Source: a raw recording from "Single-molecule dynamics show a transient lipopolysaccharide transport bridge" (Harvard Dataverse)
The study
The authors film single dye-labelled subunits (LptA, B, C, D or E) of the machine that carries LPS from the inner to the outer membrane in bacteria, inferred to be live Escherichia coli. Recordings use 0.1 s frames for tracking or 0.5-1.3 s frames for spot lifetimes.

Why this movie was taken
It is one of many recordings comparing labelled LptC with and without arabinose induction of extra wild-type LptC; here the file name says induced (concentration unknown). Grey spots are labelled LptC, the inner-membrane-anchored subunit; tag and exact dye are unknown. Cell outlines are not shown. TIRF lights only the side of each cell next to the coverslip. 150 frames, 0.10 s apart, 0 to 15.2 s, from the start of a 51 s recording; no stimulus during it. The crop is a 30.7 µm square, 0.080 µm per pixel, smoothed, with static background subtracted and fixed contrast (brightest objects saturate); no bleach or drift correction. Spots may vanish by bleaching, blinking or leaving the lit zone; some may be dye on the glass. Brightness and spot counts cannot be compared between movies.

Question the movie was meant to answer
How do individual labelled LptC molecules move, if at all, when extra wild-type LptC is induced?

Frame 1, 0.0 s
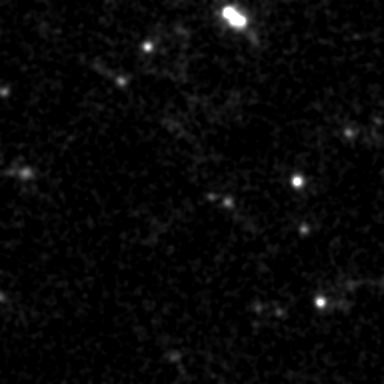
LptC is one link in the bridge that carries LPS across the E. coli envelope. From other work, the ATP-driven LptB2FG complex extracts LPS from the inner membrane and pushes it through the periplasmic domain of LptC onto LptA, which hands it to LptD/E in the outer membrane. LptC has a single transmembrane helix that packs against LptF and LptG. An LptC in a complete bridge should therefore be tethered to the slow-moving LptD, whereas one outside a bridge should diffuse in the inner membrane. Extra wild-type LptC probably competes for the limited LptB2FG sites, leaving more labelled copies unbound; the experiment asks whether these molecules move.

At the start, labelled LptC is sparse enough to resolve individually, with about a dozen separate spots of differing brightness. The compact ones stayed within roughly a diffraction-limited area during the 0.1 s exposure, but that does not prove tethering, since a slowly diffusing membrane protein would look similar. The faint, diffuse patches could be molecules moving fast enough to blur, or cell background. The saturated double object is too bright for one typical dye and is probably a cluster or dye on the glass. Mobility cannot yet be judged.

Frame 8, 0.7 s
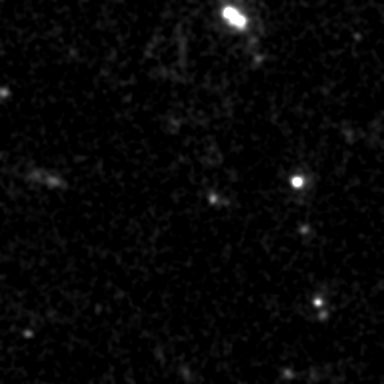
The labelled LptC population already behaves heterogeneously. Several molecules, including the brightest compact spot and its dimmer neighbour, hold position for 0.7 s. A bridge could hold LptC still, but dye stuck to glass is likelier for these two: in other induced recordings of this series with cell outlines, equally motionless spots lay off the cells, whereas LptC on cells wandered visibly. Because these stay put, stage drift cannot explain one LptC that creeps about 0.55 µm in nearly one direction over 0.6 s, then dims and vanishes. So few steps cannot separate slow membrane diffusion from movement of its cell.

Near the left edge, the diffuse signal shifts back and forth along an elongated region and sometimes shows two maxima. This supports the earlier motion-blur reading: one or more LptC molecules are probably diffusing in the inner membrane of a rod-shaped cell, outside a bridge.

Other spots appear or disappear, and the central pair swaps brightness across roughly 1.4 µm. Blinking, bleaching or passage through the lit zone could explain these changes, so they are not evidence of binding or release.

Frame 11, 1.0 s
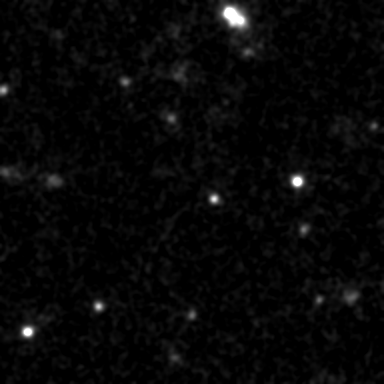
At least two mobile LptC molecules now occupy the elongated region at the left. Their signal gathers near one end, stretches along the axis, then separates into two diffuse patches almost 4 µm apart. One membrane protein could not cover that gap in a 0.1 s exposure, so this confirms the earlier "one or more" as two or more. The spacing fits one long cell or two end to end, and the blur still favours diffusion outside a bridge.

Meanwhile the brightest compact LptC spot, its dimmer neighbour and the main central spot hold position, the central one flickering in brightness.

Toward the lower left, one LptC spot brightens in place over three frames while another emerges nearby. Leaving a dark state could explain the second. The first rises too gradually for one dye switching on once, so its stretch of envelope may be moving deeper into the lit zone, or several dyes may contribute. Neither shows LptC arriving at a bridge. The lower-right spot dims in place, and its partner disappears; their fate is unknown.

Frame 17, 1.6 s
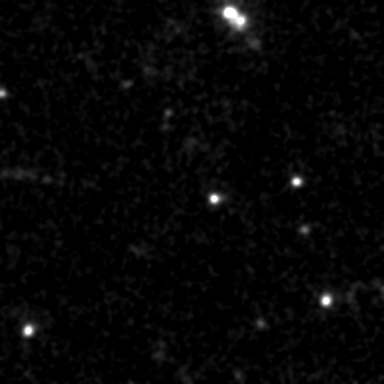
LptC is showing two mobility states side by side, and this interval gives a possible switch between them. At the lower right, a diffuse patch spreads out beside a dim spot, then a sharp, bright LptC appears within 0.1 s and stays within about 0.2 µm through 1.6 s. A diffusing copy may have been captured at a bridge site. However, diffuse signal persists alongside it and it appears roughly 0.3 µm from the dim spot, so a different dye switching on fits equally well.

The central LptC now looks less simply tethered than I described. It dims as a blurred companion appears about 1.2 µm away; the two draw closer, and one bright spot returns by 1.6 s. Either a mobile copy is overlapping a slower one, or one molecule alternates between confined and mobile states.

At the left, mobile LptC keeps redistributing along the elongated region, ending as a faint streak. One lower-left copy fades in place, consistent with bleaching or blinking rather than release.

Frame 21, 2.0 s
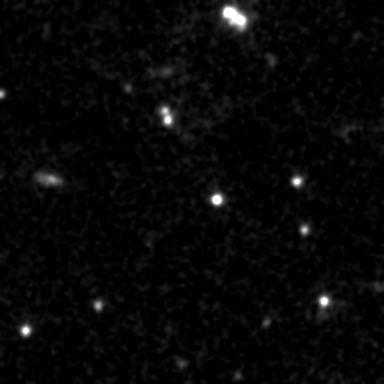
Two neighbouring LptC molecules left of the field's top-centre brighten together. Two faint compact spots were already there, about 1.1 µm apart, at 1.2-1.3 s; at 1.8 s they return at nearly the same spacing, the lower brightens first, then moves roughly 0.3 µm toward the upper by 2.0 s. Two dyes leaving dark states in step would be a coincidence. Because both were compact while dim, their stretch of envelope more probably moved deeper into the lit zone; slowing that concentrates light once smeared by motion is less likely. Capture by bridges is possible, but the lower molecule is still moving.

At the left, mobile LptC gathers from a faint streak into a brighter patch about 2 µm long, still blurred and so probably still diffusing.

At the lower right, compact LptC stays put while diffuse signal shifts from beside it to just below it, supporting a separate mobile copy nearby. The central LptC shifts about 0.2 µm in one direction while its neighbour stays fixed, so stage drift is unlikely; slow diffusion, cell movement or the earlier companion's overlap could explain it.

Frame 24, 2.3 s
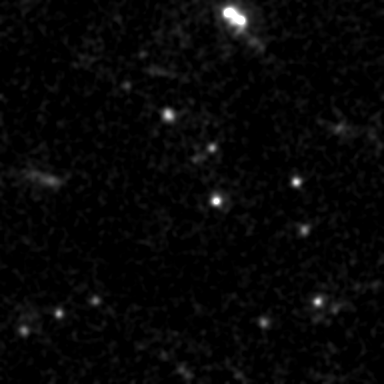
The two LptC molecules left of the field's top-centre converge from about 0.8 µm apart until a single elongated spot remains at 2.2 s. By 2.3 s that spot is rounder and dimmer, so one dye may have bleached, blinked or left the zone. At least one copy was still moving, which weakens capture of both by bridges. Their overlap is below optical resolution and does not show that they bound each other.

The lower-right compact LptC shifts about 0.5 µm in one direction over 0.3 s, amid diffuse signal, while the pair above it stays fixed. This weakens my earlier capture reading: it may be diffusing slowly or being carried by its cell, or the overlapping signal may bias its apparent position.

Between the central LptC and the converging pair, a compact copy emerges at 2.1 s and persists to 2.3 s with diffuse signal nearby. It could be a mobile copy slowing or another dye switching on. At the left, mobile LptC stretches into a streak again, so it is probably still unbound.

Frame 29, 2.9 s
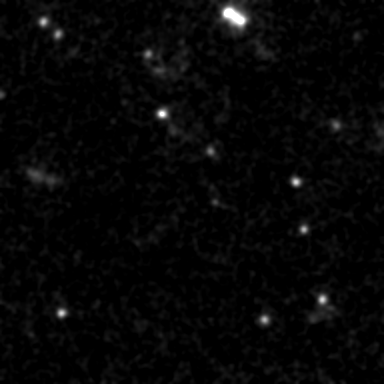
Loss of signal and changes in mobility are happening at the same time. The central LptC falls from bright to faint within two frames without leaving its site, as expected if a dye bleaches or blinks; the faint residue could be a second copy or a partly dark dye. That is not release from a bridge.

The compact copy that emerged at 2.1 s holds within about 0.25 µm until it dims at 2.9 s. Its diffuse companion disappears as it brightens, so a mobile copy may have been captured, but a bleaching neighbour fits too. At the right, diffuse LptC similarly sharpens within 0.1 s.

The converged LptC spot advances steadily, about 0.5 µm over 0.6 s, while the fixed pair stays put. Movement of its cell or slow diffusion explains this better than stable tethering in a stationary cell.

At the lower left, three LptC copies edge in the same direction by 0.2–0.4 µm, hinting at shared cell motion, before the outer two vanish. At the left, mobile LptC keeps redistributing.

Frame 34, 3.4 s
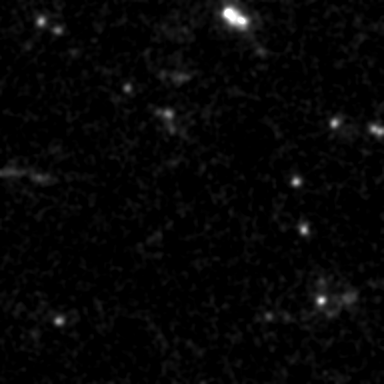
The LptC signal that seemed to move steadily as one object now looks like at least one mobile copy beside a slower one. At 3.1 s it splits into two dimmer spots almost 1 µm apart, is a single sharp spot again at 3.2 s, then smears and shifts about 0.7 µm by 3.4 s. One molecule jumping mid-exposure could also give two spots. Either way, movement of the cell alone no longer explains it; release from a bridge is possible but unproven.

At the lower right, diffuse LptC spreads more than 2 µm from the compact copy, which stays within about 0.2 µm, so the two move independently. At the right, the LptC that sharpened earlier blurs, then sharpens again at 3.3 s, so that sharpening was not lasting capture.

The copy that emerged at 2.1 s rebrightens at 3.1 s and is gone 0.1 s later, consistent with bleaching or blinking. The remaining lower-left copy creeps about 0.6 µm while the fixed pair stays put, fitting slow diffusion or cell motion.

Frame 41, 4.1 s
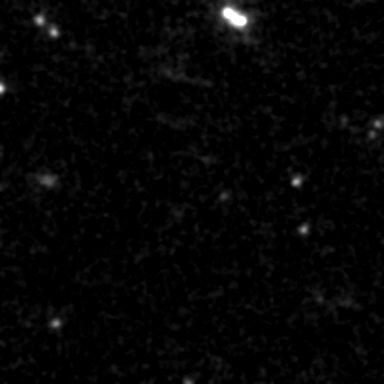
Labelled LptC in the cell left of top-centre passes through a brief pause. The copy that smeared at 3.4 s is probably the one that condenses from 3.5 s, brightens sharply by 3.6 s and stays within about 0.25 µm until 3.9 s. By 4.0 s only faint, spread signal remains there. A bridge could have held a diffusing copy for about 0.4 s, but a second dye switching on and bleaching beside a mobile copy fits too.

Near the upper-left corner, two compact LptC copies that switched on by 2.9 s behave differently. Both stay visible for most of this interval, 1.5-1.7 µm apart, and each wanders only 0.2-0.3 µm while the fixed pair holds still. Slow confined motion of this kind on a cell would suit tethering to a bridge.

At the lower right, the compact LptC almost vanishes in place by 4.1 s while diffuse signal persists beside it. Bleaching or blinking is therefore likelier than release, and the mobile neighbour looks like a separate copy. At the right, the LptC that sharpened at 3.3 s blurs at 3.5 s and is lost, further weakening stable capture there.

At the left, mobile LptC contracts from a long streak to a blurred patch, still probably unbound.

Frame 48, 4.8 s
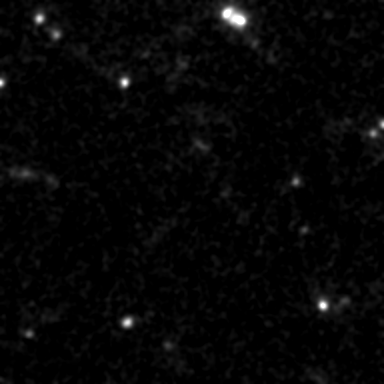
Blinking and diffusion are now separable at the lower right. The compact LptC, all but dark by 4.1 s, begins to return at 4.4 s and is bright at 4.5 s within about 0.1 µm of where it was last clear at 4.0 s, then creeps roughly 0.5 µm by 4.8 s. A dye recovering on the same slow molecule fits best, so the earlier loss was probably blinking rather than bleaching; capture of its diffuse neighbour, still partly visible, is possible. In the fixed pair, the dimmer LptC flickers almost to nothing and back more than once, and is weak again by 4.8 s, while its partner, brightest at the start, has more than halved in brightness. Neither moves, so dye loss or dark states explain this better than release.

At the lower left, one LptC creeps about 0.6 µm before fading at 4.7 s, while another, first seen at 4.5 s, moves some 0.7 µm the opposite way. That rules out shared drift and weakens my hint of common cell motion, although separate cells could move independently.

A sharp LptC appears left of top-centre at 4.7 s and holds for two frames, too briefly to call tethered. At the left, mobile LptC keeps redistributing.

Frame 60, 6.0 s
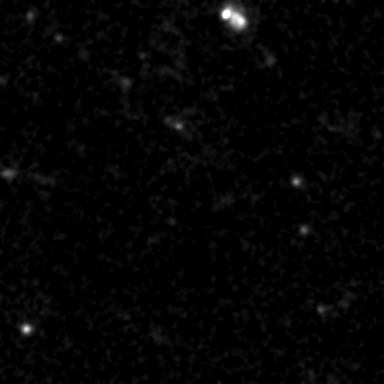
LptC left of top-centre now shows a longer dwell, so my 4.8 s caution about the spot that appeared at 4.7 s needs revising. It stays within about 0.2 µm until 5.6 s while dimming, then gives way to diffuse signal by 6.0 s. Nearly a second in place fits temporary capture at a bridge better than the earlier 0.4 s pause. Stepwise release is not shown, though; bleaching beside a separate mobile copy would look the same.

At the lower left, the bright LptC creeps about 0.7 µm and fades by 5.5 s while a diffuse signal about 2 µm away persists, so they are probably separate copies. A different LptC, almost 8 µm away and so probably in another cell, nearly vanishes from 5.2 to 5.7 s, then returns brightly within about 0.4 µm of its old site, most simply by dye blinking.

The fixed pair still holds position, while the lower-right LptC shifts about 0.4 µm before dimming. Mobile LptC at the left keeps redistributing, so both mobility states persist.

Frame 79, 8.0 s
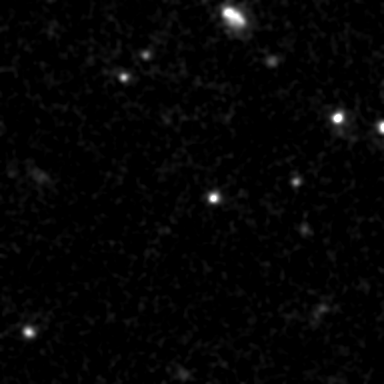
More labelled LptC molecules become confined, but capture is not the only explanation. At the right, a bright compact LptC replaces faint, diffuse signal between 7.3 and 7.7 s and stays within about 0.1 µm through 8.0 s. A diffusing copy may have docked at a bridge, yet a second dye switching on, or one landing on the glass, fits too. A neighbour about 3.6 µm away, faintly visible earlier, brightens in the same interval, so dye or illumination changes may contribute.

Left of top-centre, two LptC copies about 2.4 µm apart hold within roughly 0.3 µm from 7.3 to 8.0 s. Fainter signal lay near both sites earlier, favouring intermittent dyes or repeated pauses over two fresh arrivals. At the lower right, the compact copy that dimmed by 6.2 s recovers within about 0.1 µm of its site by 6.6 s before fading into diffuse signal after 7 s, again fitting a blinking dye on a confined molecule.

The central copy creeps about 0.6 µm and is lost by 6.7 s; the sharp one at 8.0 s, over 1 µm away, may be another molecule. The fixed pair stays put, while the left signal remains diffuse.

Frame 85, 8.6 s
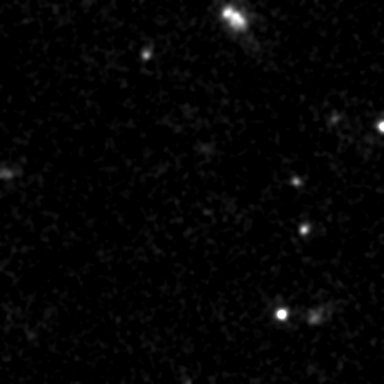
Dye switching, rather than binding or release, explains most of what labelled LptC does here. The right-hand copy that became compact by 7.7 s dims at 8.1 s, recovers by 8.3 s and dims again at 8.5 s at nearly the same site, while its neighbour stays bright. This weakens both my docking reading and a shared illumination change. Left of top-centre, one LptC vanishes at 8.1 s; the other almost disappears, then returns in place by 8.6 s, which supports blinking on a confined molecule.

The central LptC creeps about 0.3 µm, then disappears within one frame while still bright, so bleaching or blinking is likeliest.

At the lower right, another LptC brightens steadily from 8.2 to 8.6 s within about 0.2 µm. It is compact throughout, and the diffuse copy nearly 3 µm away persists, so capture of that copy is unlikely. Movement deeper into the lit zone or several dyes could explain the gradual rise.

The fixed pair holds position, while diffuse LptC at the left shifts over 2 µm, probably still unbound.

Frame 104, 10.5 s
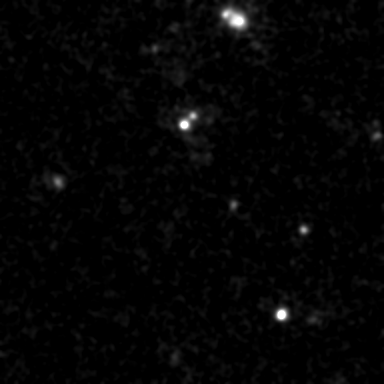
Confined and mobile LptC still coexist, and dye switching remains the main confounder. Left of top-centre, one LptC copy, bright at 8.8 s and dim again by 8.9 s, is bright from 9.4 s beside a fainter signal. By 10.2 s the lower-left copy is the bright one, and the two lie about 1 µm apart, down from roughly 1.5 µm. Around 10.1 s both are seen at similar brightness, so two slowly moving copies with intermittent dyes fit better than one molecule jumping between sites. Most of the approach comes from the lower-left copy, which argues against both being held in stationary bridges.

The lower-right LptC stays within about 0.2 µm throughout, while diffuse signal beside it shifts and fades. It creeps slowly rather than standing dead still, which fits a confined molecule on a cell better than dye on glass. In the fixed pair, the member that was brightest at the start, by now the dimmer one, drops to background within one frame at 9.3 s, as a bleaching or blinking dye would, while its partner holds position. A central copy holds position from 9.6 s.

At the left, mobile LptC condenses from a streak into a rounder patch by 10.5 s, perhaps slowing near a cell end, but is still blurred.

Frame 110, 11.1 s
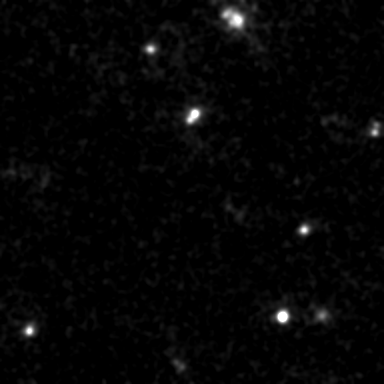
The clearest candidate for a bound-to-free switch here is the central LptC. It had stayed in place since 9.6 s, but from 10.9 s it dims and broadens, and by 11.1 s only a faint streak about 1.5 µm long remains. Release into the inner membrane would look like this, but so would bleaching beside a separate mobile copy.

The close pair left of top-centre can be separated throughout, so two labelled copies are present. Their spacing narrows unevenly from about 1.0 to 0.6 µm, mainly because the lower copy advances by roughly 0.6 µm while the upper shifts by about 0.3 µm. The approach therefore continues, and at least the lower copy is creeping rather than held at a fixed bridge.

Two other LptC copies, above this pair and at the lower left, brighten over three or four frames within about 0.3 µm, more gradually than single-dye switching. Slowing, movement deeper into the lit zone or several dyes could explain this.

At the left, the rounder patch spreads again within 0.2 s, so any slowing was brief. The bright lower-right copy stays confined.

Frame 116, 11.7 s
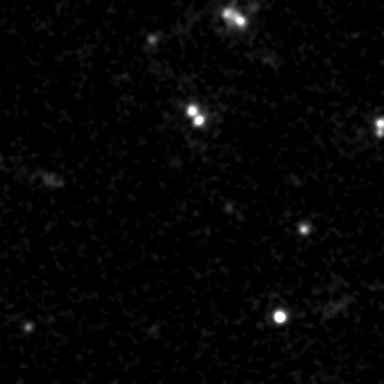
The two labelled LptC copies left of top-centre slide past each other. They draw together until they merge into one elongated spot at 11.3 s, about 0.4 µm apart, then separate to nearly 1 µm by 11.7 s, as the line joining them turns progressively by roughly 70°. The smooth turn suggests that the lower copy passed beneath the upper one and out the other side, moving about 0.7 µm while the upper shifted about 0.4 µm, although brightness cannot prove their identities through the merger. Slow membrane diffusion fits, as does relative movement of touching cells; simple rotation of one cell would not change their spacing this much.

The LptC copy above them creeps about 0.8 µm while brightening and then fading, so it too is mobile or carried by its cell. At the centre, a faint remnant lingers almost in place instead of roaming, which weakens my release reading and favours bleaching or a partly dark dye.

At the lower right, compact LptC stays within about 0.2 µm while its diffuse neighbour spreads into a streak, so confined and mobile states persist.

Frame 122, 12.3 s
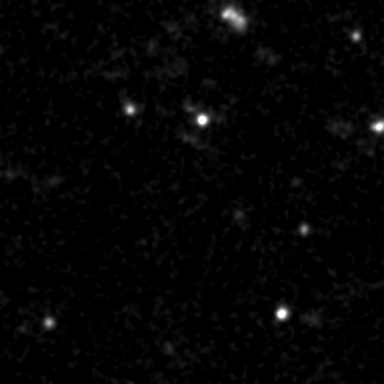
The two LptC copies left of top-centre keep moving apart, now along a nearly fixed line. The line joining them turns only until 11.8 s, but their spacing grows from about 0.9 to 1.3 µm by 12.2 s. The lower copy stays within about 0.1 µm from 11.9 to 12.3 s, so most of the later separation comes from the upper one. One copy is therefore pausing, possibly at a bridge, while the other creeps; a steadily turning cell is less likely. The upper copy nearly goes dark at 12.0 s, returns close to its site by 12.1 s and is almost lost again at 12.3 s, most simply by dye blinking.

At the lower left, one LptC seems to have moved about 2 µm, but a second copy appears by 12.0 s and coexists with the first until 12.2 s, so these are two molecules. Left of the close pair, another LptC brightens in place from 12.1 s without a clear mobile precursor, which gives little support for capture.

The bright lower-right LptC shifts only about 0.3 µm while diffuse signal beside it redistributes. Mobile LptC at the left fades from a streak into two faint patches, probably still unbound.

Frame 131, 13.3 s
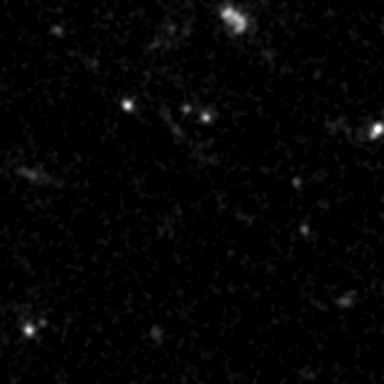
The confined LptC at the lower right goes dark without any sign of release. It stays within about 0.2 µm while dimming at 12.6 s and recovering by 12.8 s, then is lost within one frame after 13.2 s while still bright. Its diffuse neighbour ranges over about 2 µm in this interval and was already some 5 µm away while the compact copy still shone, so it is not the lost molecule let go. Blinking or bleaching fits best. Its slow wander since 8.2 s, a few times that of the fixed pair, makes glass-bound dye less likely and confinement on a cell, perhaps in a bridge, more likely.

The member of the fixed pair lost at 9.3 s, brightest at the start, apparently returns weakly at its old site by 13.1 s, favouring blinking, or one of several dyes there, over complete bleaching.

At the lower left, two LptC copies are visible again from 12.6 s and approach from about 2 to 1.3 µm, so at least one moves slowly. The close pair left of top-centre continues to separate, from about 1.3 to 1.7 µm, its lower copy dimming and partly recovering with a shift of about 0.4 µm. Mobile LptC at the left brightens into a streak, probably still unbound.

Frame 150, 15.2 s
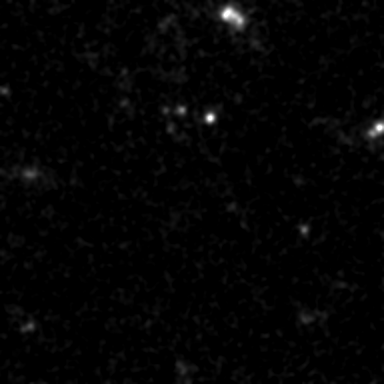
The upper LptC of the pair left of top-centre comes back in place, most simply by blinking. Faint at 13.9 s, it brightens over 0.2 s to full intensity by 14.1 s, stays bright through 14.7 s and is dim again by 14.9 s, staying within about 0.3 µm. It had been just as bright at 11.7 s, so a second molecule joining it is not needed, although diffuse signal nearby leaves brief capture possible. The pair widens from about 1.7 to 2.3 µm by 13.9 s, closes to about 1.9 µm at 14.6 s and widens again, so both copies still creep. The copy to their left flickers and nearly disappears in place.

At the lower right, diffuse LptC ranges back and forth over about 3 µm. From 14.6 to 15.2 s it passes through intermediate positions toward the far end, as one fast, unconfined copy could; another single-span inner-membrane protein, TonB, was estimated near 5 µm²/s on millisecond timescales [PMC5147803]. Two intermittently visible copies also remain possible.

Mobile LptC at the left condenses into a patch, still blurred. In the fixed pair, one spot keeps its position while the other is lost again by about 13.7 s, so motionless and mobile signals both persist under induction.

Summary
From other work, LptB2FG uses ATP to push LPS from the inner membrane through LptC to LptA, then LptD/E. LptC in a complete bridge should be slow and confined; unbound LptC should diffuse.

Labelled LptC showed three behaviours. Two spots, the fixed pair, never moved: one kept its site from 0 to 15.2 s, while the other, brightest at the start, faded by more than half by 4.8 s, dropped out within one frame at 9.3 s and returned weakly around 13 s. Other compact copies crept 0.3–0.8 µm within about a second, such as one at 0–0.6 s and the lower-right copy by 4.8 s. Blurred LptC kept redistributing along an elongated region at the left, probably the inner membrane of one or two cells. Pauses occurred, notably left of top-centre at 4.7–5.6 s. Nearby, two copies approached from 1.5 µm at 9.5 s, merged at 11.3 s and parted to over 2 µm by 13.9 s, one of them creeping about 2.5 µm overall if identities held. Most losses happened in place, favouring blinking or bleaching over release. The fixed spots rule out stage drift as the cause.

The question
Partly answered. Under induction, most compact LptC is confined but not motionless: copies followed for 1.5 s or more typically wander 0.15–0.35 µm (r.m.s.), and others blur. The fixed pair moves only about 0.05 µm and should not be counted as bridge-bound. In two other induced recordings with cell outlines, all 11 equally still spots lay off the cells, whereas 86 of 92 wandering copies lay on them, so these are probably dye on glass. Better bridge candidates are slow copies such as the lower-right one at 8.2–13.2 s and the upper-left pair at 2.9–5.1 s, although the movie cannot prove a bridge and shows no unambiguous switch. The left-hand signal at 2.3, 4.8 and 15.2 s shows redistribution. Against two uninduced recordings, median movement per 0.1 s overlaps (0.08–0.10 µm induced, 0.09–0.14 µm uninduced), and differing spot densities affect the linking, so no displacement of labelled LptC by extra LptC can be claimed.

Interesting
1. Compact LptC repeatedly reappears near the same places, as at the lower left (2.3, 4.8, 11.1, 15.2 s) and right edge (4.8, 11.1, 15.2 s). These could be bridge sites receiving successive copies, or blinking dyes. Confidence is moderate for recurrence and low for rebinding. Fixed-cell blinking controls and two-colour imaging with LptF/G or LptD could test this.

2. Some streaks reach 2 µm or more within 0.1 s. TonB, another single-span inner-membrane protein, was confined to about 0.27 µm but estimated near 5 µm²/s on millisecond timescales [PMC5147803]; unconfined, that could smear one molecule over a micrometre or more. Fast unbound LptC, several copies, or freed tag or dye could explain the streaks. Confidence is moderate. Gel analysis for cleaved tag, sparser labelling and millisecond or stroboscopic exposures would help.

3. Creeping LptC may be the bridge-bound state itself, since the outer-membrane protein FepA also wanders, within about 0.18 µm [PMC5147803], and inner-membrane TolA slows when a bridge links it to outer-membrane proteins [PMC5852019]. It could instead be LptB2FGC lacking a complete bridge, or moving cells. Confidence is low. Cell outlines, a fixed-cell control and co-tracking with LptD or LptB, with LptA depleted, could test it.

